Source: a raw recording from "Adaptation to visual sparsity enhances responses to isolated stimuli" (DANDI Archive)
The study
The authors image genetically targeted neurons of the motion-vision pathways in the optic lobe of living, head-fixed Drosophila by two-photon microscopy while the fly views light and dark patterns. They ask whether responses depend on stimulus sparsity, that is, whether contrast changes are rare and isolated or dense.

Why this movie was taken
It is one of many recordings made to compare cell types and stimuli, not chosen for what it shows. Mi1 neurons (ON-pathway medulla cells) express GCaMP6f (brighter = more calcium) and the light-gated activator Chrimson (UAS-GC6f, UAS-ChrimsonR; R19F01). Female, 2-7 days old; one optical plane, 930 nm excitation. Top: background-subtracted fluorescence. Bottom: difference from each pixel's clip median (grey none, white brighter, black dimmer). This is the first minute of about 10 min: 168 frames, each averaging 3 raw frames, about 0.36 s apart; the rate is inferred, so times are approximate. Stimuli, activating light and their timing are not recorded; scale and orientation are unknown. Speckle is photon noise. Large alignment jumps were undone in 59 raw frames; remaining whole-image jumps or paired black and white edges may be motion, and faint stripes stray light. Bleaching is uncorrected.

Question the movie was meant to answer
Does Mi1 calcium change during the recording, where and when, and are changes local or shared across the field?

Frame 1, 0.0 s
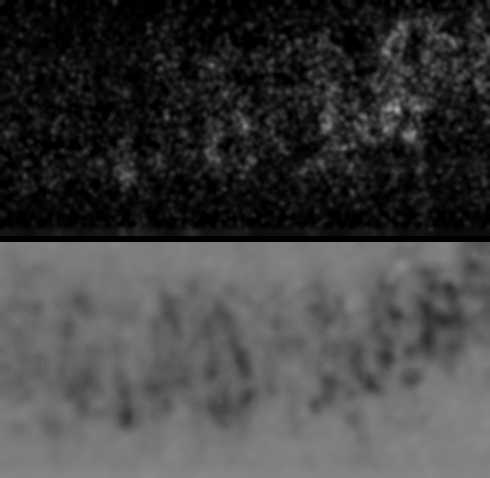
Mi1 neurons are starting this minute with calcium below their typical level for the clip. The difference image is darker than the median in elongated patches that follow the neurites across most of the field, while the raw GCaMP6f signal is faint, with a few brighter clumps. Bleaching would make the first frame brighter, so it does not explain this deficit. Low activity before a later rise is the simplest reading, although a small shift in position or focus could contribute.

From other work, each medulla column has one Mi1 cell, its neurite running through the layers with arbors near M1, M5 and M9-10. Photoreceptors drive L1, whose glutamate inhibits Mi1. Brightening reduces that glutamate release, so Mi1 depolarises, calcium enters, and it releases acetylcholine onto T4, the ON motion detector. The patches here are probably stretches of such columnar arbors, but the layer cannot be identified.

Because neighbouring columns view neighbouring points in space, a local stimulus should raise calcium in a few columns, and a full-field flash or Chrimson activation in many. The experiment can therefore ask whether changes are local or shared. Here the low state is widespread but uneven, and one frame cannot reveal its cause.

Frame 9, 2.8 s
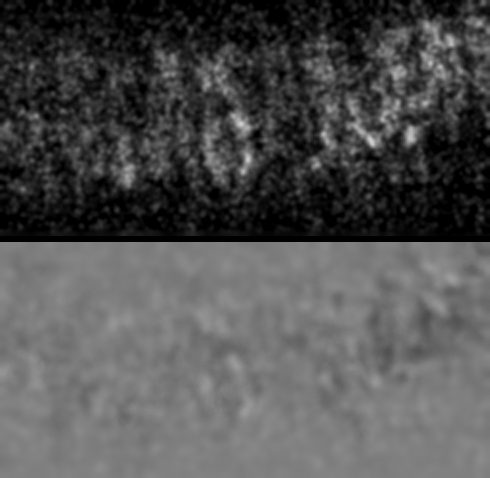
Mi1 calcium climbs from its low start in two stages, the first uneven and the second shared by every arbor. Within about 0.4 s the mid-field loops roughly double and the cluster and strands rise by about half, and the compact clump beside the cluster reaches its median by 0.7 s. The loops stall at about two thirds of median and then sag slightly, while the fainter-side arbors stay near a third until 2.5 s. In the single step to 2.8 s all of them rise together, to roughly 75-90% of median, the fainter side more than doubling.

The last step suggests one input reaching many columns. At 2.5 s the background rises from one scan line onward, including beyond the arbors, so a light probably came on mid-scan just before it. Wide-field brightening would relieve L1's glutamatergic inhibition and let calcium enter Mi1; Chrimson drive could act similarly. The uneven first stage could reflect columns receiving different input, or a small focus change. Apart from the compact clump's brief peak, this is a partial return toward typical calcium rather than a response above it.

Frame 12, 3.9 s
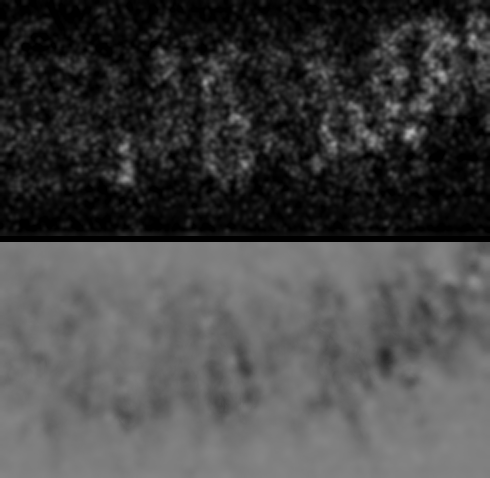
Mi1 calcium has fallen back well below its typical level across most of the field, in one nearly synchronous step. The arbors hold at about 80% of their median through 3.2 and 3.6 s, with mixed local changes in the cluster partly due to motion, then drop together to about half by 3.9 s. The looped mid-field arbors and those on both sides turn darker than median along their lengths. The loops and compact clumps remain recognisable and keep their places, so sideways movement is unlikely, though a focus shift could still contribute.

Like the step up at 2.8 s, this fall suggests an influence shared by many columns, and together they bound a pulse of about a second. Wide-field dimming could end it: L1 would release more glutamate, reducing calcium entry in Mi1, and GCaMP6f can decay over a few hundred milliseconds. The end of Chrimson drive is another possibility. Both are guesses without stimulus timing. The return of a low state resembling the first frame shows that it was not merely a start-up effect.

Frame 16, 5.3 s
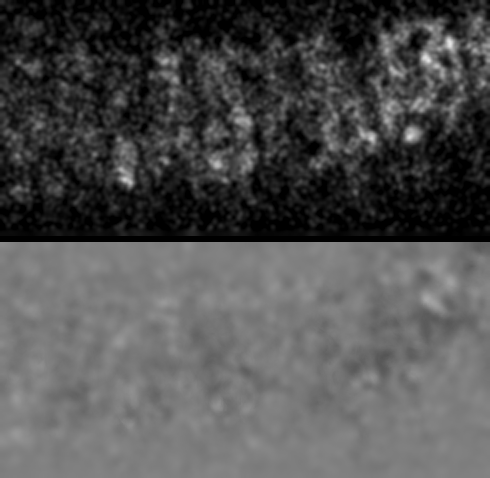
Mi1 calcium sinks further, is lowest at 4.3 s, then recovers in one largely shared step. At 4.3 s the arbors are down to about a third of their median and the brightest cluster stands out as a dark network; the deficit persists at 4.6 s. By 5.0 s every region has roughly doubled, back to about 80% of median. Parts of the brightest cluster lag, and at 5.3 s it is a mix of small excesses and deficits, partly motion.

Like the step at 2.8 s, this rise is nearly synchronous, so neighbouring columns probably share a cause. It comes about 2 s after the earlier one, and again one frame earlier, at 4.6 s, the background rises in the later scan lines, including beyond the arbors. That is stray light rather than calcium, and it suggests a light turning on just before the recovery. A wide-field brightening that relieves L1's glutamatergic inhibition would suit best; Chrimson drive is also possible, a return of focus less so. Calcium has again come back toward typical rather than exceeding it.

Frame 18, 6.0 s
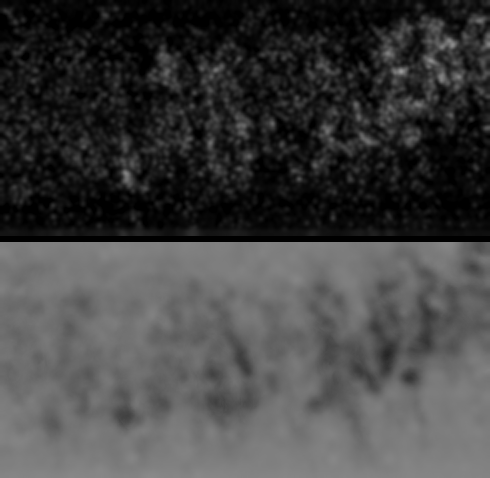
Mi1 calcium falls again across most of the field, only about a second after its last recovery, this time over two frames. At 5.7 s the loops and parts of the brightest cluster dip, while the compact, terminal-like clump beside that cluster stays bright. By 6.0 s the clump has dimmed too, and all arbors are down to about a third of their median.

The two falls begin roughly 2 s apart, as do the two rises, which makes a repeated shared influence more plausible. At 5.7 s the background is raised only in the earlier scan lines, including beyond the arbors, so a light probably went off mid-scan just as calcium began to fall. Wide-field light and dark, each about a second long, would do this: dimming restores L1's glutamatergic inhibition, Mi1 calcium entry drops and GCaMP6f signal decays. Intermittent Chrimson drive remains possible. The later loss in the clump could reflect a different time course in that compartment or column, although it also looks more diffuse at 6.0 s.

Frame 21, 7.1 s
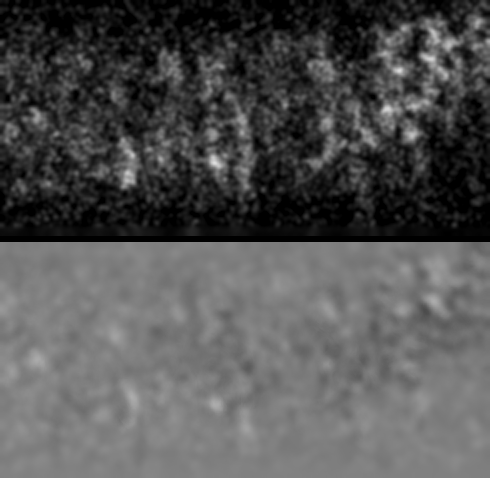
Mi1 calcium reaches a trough at 6.4 s, about a quarter of its median, then recovers over the next two frames. At the trough the deficit traces the mid-field loops, the compact clumps and the whole brightest cluster. By 6.7 s the fainter side has risen furthest, to about two thirds of its median, while the upper loops and the brightest cluster lag at about half. By 7.1 s most arbors are back to 75-100%, with small excesses in a fainter-side clump and the lower loops; mixed light and dark in the cluster is partly motion.

At 6.4 s the background rises abruptly from one scan line onward, including beyond the arbors, so it is stray light rather than calcium. It probably marks a light turning on mid-scan, and, as at 4.6 s, recovery follows in the next frame. This strengthens a light-linked cause: brightening that relieves L1's glutamatergic inhibition, or Chrimson drive. The two recoveries are about 1.8 s apart, like the falls, suggesting repetition. Refocusing could contribute, since fine neurites also sharpen.

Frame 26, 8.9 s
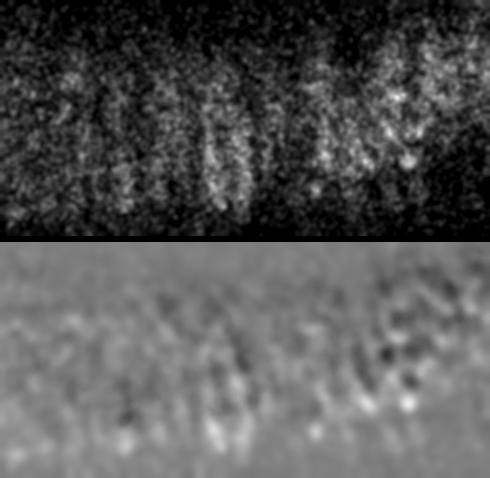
Mi1 calcium goes through another, shallower dip, then begins to rise again as the arbors are displaced. They hold at about 85% of median at 7.5 s, begin to dim at 7.8 s and are lowest at 8.2 s, near 50% in the brightest cluster and upper loops but still above 75% on the fainter side. By 8.5 s the fainter side and lower loops have recovered and the cluster still lags.

Falls and rises both keep recurring about 2 s apart, and the light keeps step: at 7.5 s the background is slightly raised only in the earlier scan lines, and at 8.5 s it rises in the later ones. A light on for about a second and off for about a second, acting through L1, is now the likeliest driver, with Chrimson drive still possible. The uneven depth suggests columns share its timing but not its strength, although cluster motion exaggerates the difference.

At 8.9 s the arbors shift together: clumps and loop ends leave dark traces beside bright new positions, so those contrasts are not local calcium events. Followed to their new positions, the loops and cluster are brighter than at 8.5 s, so the rise probably continues, though a focus change could add to it.

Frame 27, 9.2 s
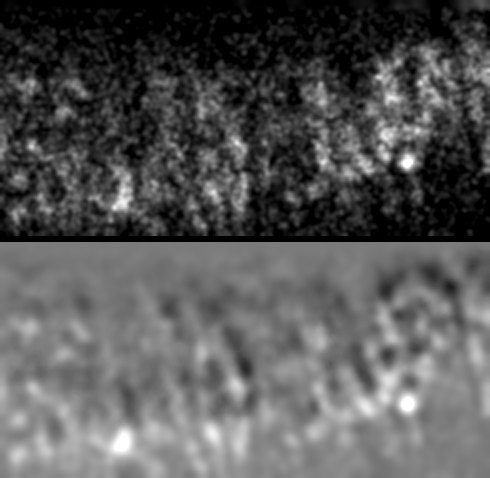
The Mi1 arbors are still displaced and appear to be sampled at a slightly different depth, so most of the local contrast in this step probably reflects movement, or a step in alignment, rather than calcium. The mid-field loops, nearly continuous at 8.9 s, break into separate patches, while a terminal-like clump on the fainter side becomes a larger, elongated bright patch. In the brightest cluster, the outer border stays darker than median and the opposite side brighter, as expected if the whole network is off its usual position.

Followed to their new positions, the two compact clumps gain most: the fainter-side one nearly doubles and the one beside the cluster rises by about 40%, while the loops and strands change little. A local calcium rise in these two compartments is possible, from their columns' own L1 input or from Chrimson drive. However, structures changing shape, with some fading as others brighten, fit an altered focal plane better. Only if the excess persists once the arbors realign would calcium be the stronger reading.

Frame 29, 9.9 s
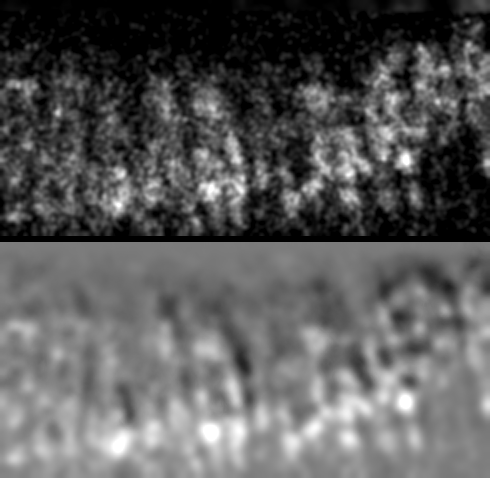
Mi1 calcium appears to be rising across most of the field, beyond anything reached in the earlier pulses, even though the arbors remain displaced. Followed to their new positions, the lower loops, the strands, the fainter side and both compact clumps stand at about 115-155% of their median by 9.9 s, against about 80-90% at the earlier peaks. The upper loops and the brightest cluster have not yet joined, at about 85-100%. Relief from L1's glutamatergic inhibition or Chrimson drive could produce such a broad gain. Sharper outlines suggest that refocusing contributes, so its size is uncertain.

The compact clump beside the cluster dims and changes shape at 9.6 s, then is bright again at 9.9 s, a one-frame change too brief to interpret. The fainter-side clump stays bright. The next shared dip, due about now if the 2 s repetition held, does not occur, and following the arbors shows that displacement is not hiding it. Either the light stayed on, or something now holds Mi1 calcium up when it goes off.

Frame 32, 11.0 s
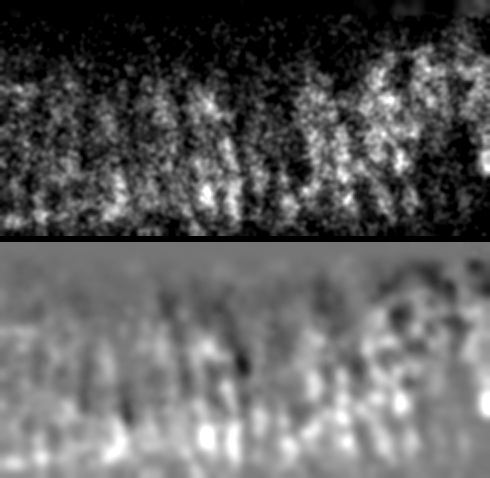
Mi1 calcium reaches a high level in every region over this second, the brightest cluster included, while the arbors stay displaced. Followed to their new positions, the lower loops and both compact clumps stand at about 145-160% of median, the strands near 130%, and the cluster and upper loops just above 100%. No dip follows, so the low phase of the repeated cycle is gone.

At 10.6 s the arbors and the dark gaps between them brighten together by a small amount. The part in the gaps is stray light, about 2 s after the one at 8.5 s, so the light pulses have probably continued rather than paused. What has changed is the response: between pulses Mi1 calcium no longer falls. Strong tonic depolarisation, for example from Chrimson drive or a change in the fly's state, could do that, as could GCaMP6f nearing its ceiling, but these are guesses.

The ring-like arbor between loops and cluster opens into parallel, column-like strands by 10.7 s, and the compact clump elongates. This reshaping is too structural for calcium alone and probably reflects slow drift in depth.

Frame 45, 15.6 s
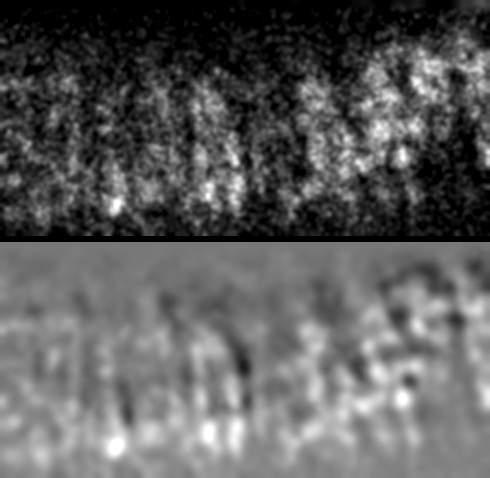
Mi1 calcium stays on a high plateau through these 4.6 s in every main compartment. Followed to their displaced positions, the loops, strands, clumps and cluster vary by only about 10% around a level 25-30% above median, with no dip in any frame. Only the fine strands beyond the cluster fade, by about a fifth, and the terminal-like clump at its far side lies at the edge of the field, where drift can remove it. Slow change in depth or position is the likelier reason for both. The fainter-side clump keeps its brightness and mainly condenses from a streak into a spot.

The light pulses probably go on. At 12.4 and 14.6 s the dark gaps between arbors brighten briefly, on the same 2 s schedule as before, which also explains why the cluster seems to fill in at 12.4 s. In another Mi1 recording of this study, without Chrimson, calcium pulses recur every 2 s from 3.5 s until 15.6 s and fall close to baseline between them. Here the fall between pulses is missing, so the unusual feature is sustained calcium, not a missing input.

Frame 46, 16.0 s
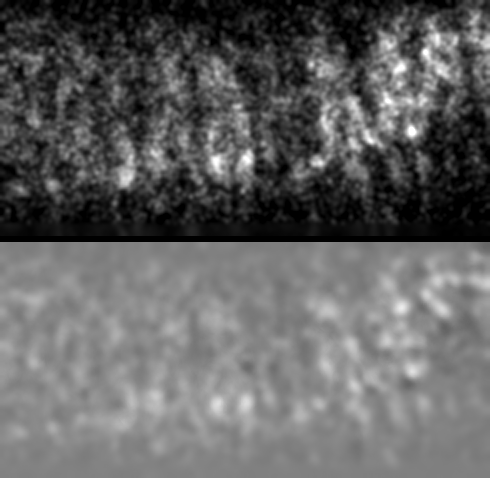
The Mi1 arbors return in a single step to roughly their usual positions, and their calcium proves to be well above its typical level everywhere. The dark traces beside the loops and inside the brightest cluster almost vanish, so displacement produced most of the paired contrast since 8.9 s. The displaced stretch lasted 20 frames, or 60 raw frames, almost exactly the number in which alignment was undone, so part of the shift may come from processing rather than from the brain.

The excess itself survives: every region is about 20-45% above median, with few matching deficits, and continues smoothly from the level just before the return. The fainter-side clump is still about 40% above its median, so its earlier excess was mostly real signal. Because the arbors also match their earlier shape well, and are about 60% brighter than at the pulse peaks around 3 to 7 s, higher calcium is more likely than better focus. Weaker L1 inhibition or Chrimson drive could raise many columns together. The arch between loops and cluster has regained its outline, so focus may add a little. There is no shared dip.

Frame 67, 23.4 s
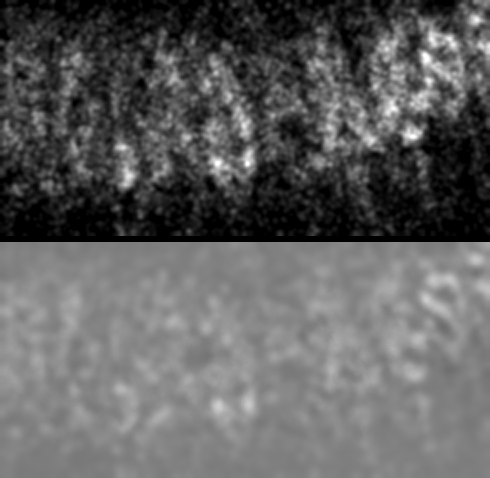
The Mi1 arbors hold the highest sustained signal so far for about seven seconds, roughly 20-50% above median in every region, with no shared dip in any frame. Now that the arbors are back near their usual positions, this is firm evidence that the pulsed pattern of the first 8 s has been replaced by a raised, steady state. Bleaching cannot explain the excess, because the same arbors peaked at only about 80% of median earlier, at about 3 to 8 s. It could explain the slow decline seen here, about a tenth from 16.7 to 23.4 s, though adaptation would look similar.

A small shared brightening at 16.7 s is the last that fits the 2 s schedule of light pulses; after it the signal shows no clear rhythm. The loop ends flicker by a few per cent from frame to frame, too little to count as responses. Tonic depolarisation, from weak L1 inhibition, Chrimson drive or a changed behavioural state, could hold calcium up, but nothing here tells them apart. The arch between loops and cluster sharpens at 18.5 s and is blurred by 23.4 s, suggesting small depth changes; paired edges in the cluster remain probable motion.

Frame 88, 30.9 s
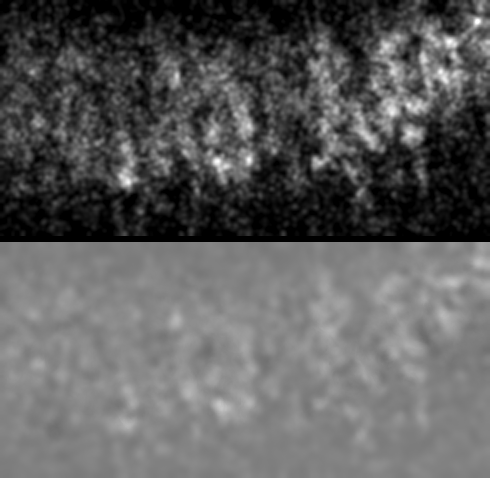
Mi1 calcium stays on its raised plateau for another 7.5 s, about 15-35% above median in all regions, with no shared rise or dip in any frame. It sinks by only a few per cent, a slope that bleaching or slow adaptation could give.

The paired loop ends trade brightness: one leads at 25.9 s, the other at 27.0 s, and both are more even at 28.4 s. These reversals resemble frame-to-frame flicker, so they do not establish independent column responses. The arch around the compact clump sharpens from 27.0 s and blurs again by 30.9 s, more likely small depth changes than calcium.

The quiet is notable. In another Mi1 recording of this study, without Chrimson, whose early pulses matched these in timing, calcium rises several-fold between 24 and 28 s. If the same stimulus was shown here, the plateau hides or blocks the response: Mi1 may already be depolarised, GCaMP6f may be near its ceiling, or this column set may simply not have been stimulated. In other work, Mi1 responds mainly to contrast changes and adapts to steady light, so steady light alone is a weak explanation. Chrimson drive or a changed state fits better, but is a guess.

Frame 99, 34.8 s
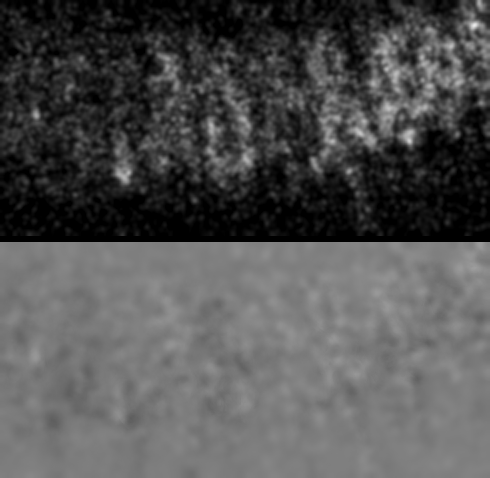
Mi1 calcium comes down from its raised plateau, slowly at first and then fast, and the fainter side leads. The excess in the loops and the cluster persists through 32.7 s, outlining a lower loop as a ring at 32.3 to 32.7 s. All regions sink a little to 33.4 s. The fainter-side arbors then pass below their median by 34.1 s and reach only about 60% of it by 34.8 s, while the loops are near 80% and the strands and cluster still above 90%.

The fast part takes under a second on the fainter side and later elsewhere, so this is a fall that starts in some columns before others, not the shared one-step falls of the early pulses. Stronger L1 inhibition beginning in columns that view one part of space could do this, as could the end of Chrimson drive reaching cells unequally; which one is a guess. Bleaching should be more gradual. The loops and compact clumps keep their shape and place, arguing against a large displacement, though a small focus shift could account for part of the loss. A one-frame brightening at 31.6 s also lifts the dark background, so it is stray light.

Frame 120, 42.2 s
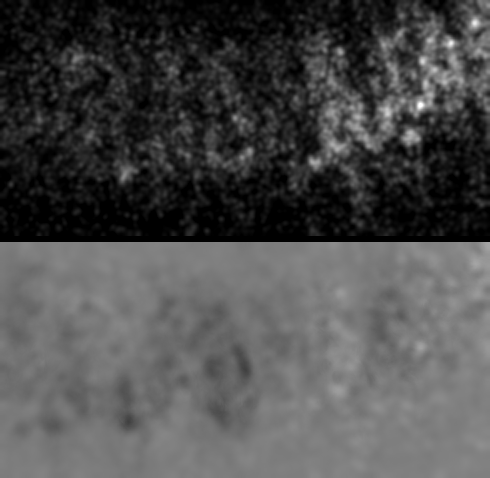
Mi1 calcium goes through a trough, a brief wave of recovery, and then a deep fall confined to one side. The decline bottoms out at 35.1 to 36.2 s, the fainter side first and the cluster last. Recovery follows in the same order: the fainter-side arbors double to peak by 36.6 s, the loops and strands by 36.9 s, and the cluster by 37.3 to 37.6 s. Calcium then falls in two stages, with a small rebound at 39.0 s. By 41.2 s the fainter side and loops are at about 35-50% of median and stay there, while the strands and cluster remain at 80-90%.

A rise that crosses neighbouring columns in about a second would fit an edge or bar crossing neighbouring points in space, each column escaping L1 inhibition in turn. In another Mi1 recording of this study, without Chrimson, calcium also rises between 36.2 and 38 s, which supports a visual cause. The later regional low could be stronger L1 inhibition in columns viewing one part of space, or a lost tonic drive. The arbors keep their places, but a slight tilt could dim one side and spare the other, and the loop's outline also weakens.

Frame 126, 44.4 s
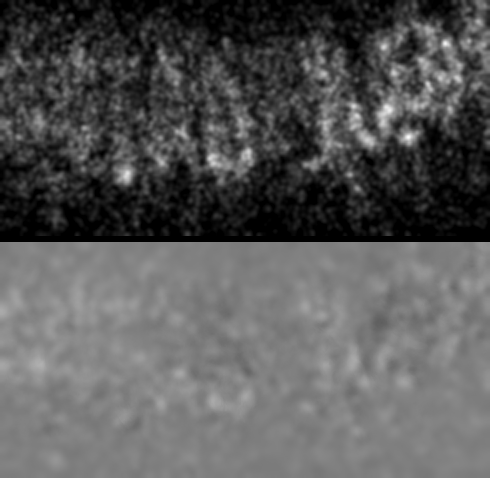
The regional calcium low ends, and the fainter-side Mi1 arbors go on to exceed their median. Until 43.7 s the mid-field loops and fainter side stay at about half. Between 43.3 and 44.0 s the fainter side doubles, and by 44.4 s it is about 25% above median; the clump is bright and compact, the lower loops are back at their median and the upper loops still slightly below. The strands and brightest cluster rise only slightly, from a much milder low. Every region, the cluster included, reads lower in the single frame at 43.7 s; a uniform drop in background causes this, so it is stray light disturbing the baseline rather than calcium.

A rise led by the fainter side fits the end of a local inhibitory period: brightening in that part of space would reduce L1's glutamate and let Mi1 calcium rise. Another Mi1 recording of this study, without Chrimson, begins a strong response at 44.4 s, so a visual cause is the better reading. Evenly delivered Chrimson light would be expected to raise the cluster as much. A reversed tilt or depth change remains possible, because by 44.4 s the cluster opens into a clearer ring.

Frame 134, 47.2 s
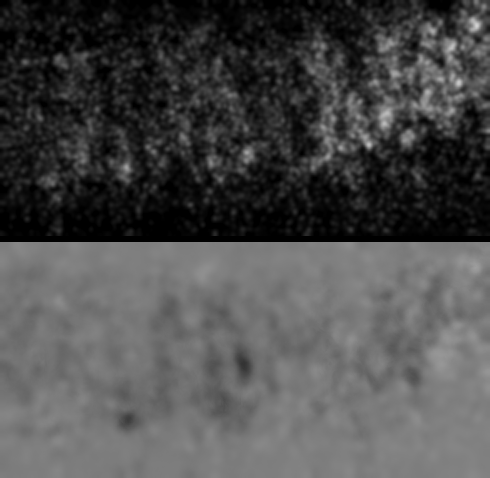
Raised calcium passes across the Mi1 arbors in sequence and then drains away in the same order. The fainter side peaks at 44.4 s, just before this interval, and is already falling at 45.1 s. The loops peak at 45.1 to 45.4 s, at about 110% of median, the strands at 45.4 s, and the cluster last and weakest, just above its median at 45.8 s. The loops then fall to about 80% by 46.1 s. By 47.2 s they and the fainter side are at about half, the compact clump at about two thirds, and the cluster has lost less than a fifth.

The peak takes roughly 1.5 s to cross the field, as an edge or bar crossing neighbouring columns' views would produce: each column escapes L1 inhibition in turn and calcium decays behind it. The same direction and pace were seen near 37 s, and another Mi1 recording of this study, without Chrimson, is also active from 44.4 to about 47 s. A visual sweep is therefore a better reading than tissue rocking, although some depth change is likely: at 47.2 s the cluster's ring fills in and the clumps lose definition. Bleaching cannot explain these reversals.

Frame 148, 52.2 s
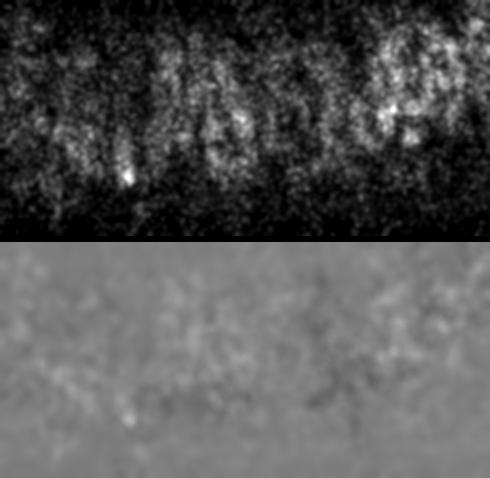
Mi1 arbors sink to a common low at 47.6 s and then recover one after another over about 4 s. The fainter-side clump brightens first, from 47.9 s, while the lower loops are still at about half of median. The upper loops reach their median only at about 50.8 s and the lower loops by about 52 s; neither clearly exceeds it. The strands between loops and cluster keep fading, to about 60% at 49.7 s, rebound at 50.8 s and remain partly low. The cluster returns to its median by about 50.4 s.

This rise is slower and less orderly than the wave near 45 s, and another Mi1 recording of this study, without Chrimson, is silent over these seconds, so a visual response is not needed to explain it. Much of it is probably a change of depth or position. The lower loop re-forms as a ring by 51.5 s, thin neurites become visible beyond the clump, and the loops' lower border stays dark while their upper parts recover. Calcium alone would not rearrange the arbors this way. Columns released from L1 inhibition at different moments, or returning tonic drive, could still underlie part of it.

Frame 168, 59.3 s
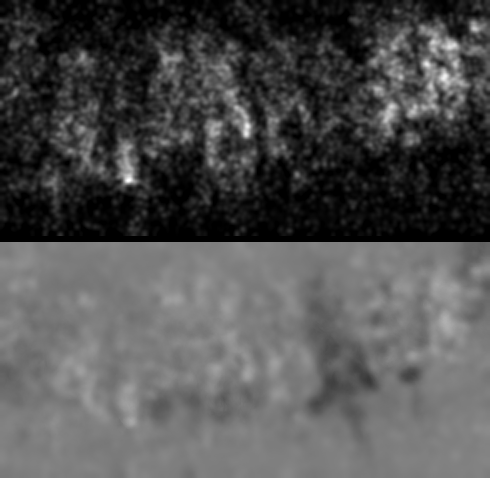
Mi1 arbors show a broad brightening lasting about 2 s, then a loss confined to one region that lasts to the end of this interval. From 52.5 to 54.3 s the fainter side, loops and cluster rise to about 110-130% of median. The cluster peaks first, at 53.2 s, the strands at 53.6 s, the lower loops at 54.0 s and the fainter side last, at 54.3 s, the reverse of the order near 37 and 45 s. The strands fade from 54.3 s to about half, and the compact clump joins them. The lower loops dim most around 56.8 s, then partly recover.

An edge moving the opposite way across the columns' views would give this reversed order, and another Mi1 recording of this study, without Chrimson, also responds from 52.9 s, so the brightening is probably a visual response. That recording responds again at about 55.7 s; here only a one-frame stray-light step appears then.

Stronger L1 inhibition in a few columns could cause the local loss, but a depth change is more likely: the strands nearly vanish while the neighbouring loop sharpens into thin neurites and the fainter-side clump elongates.

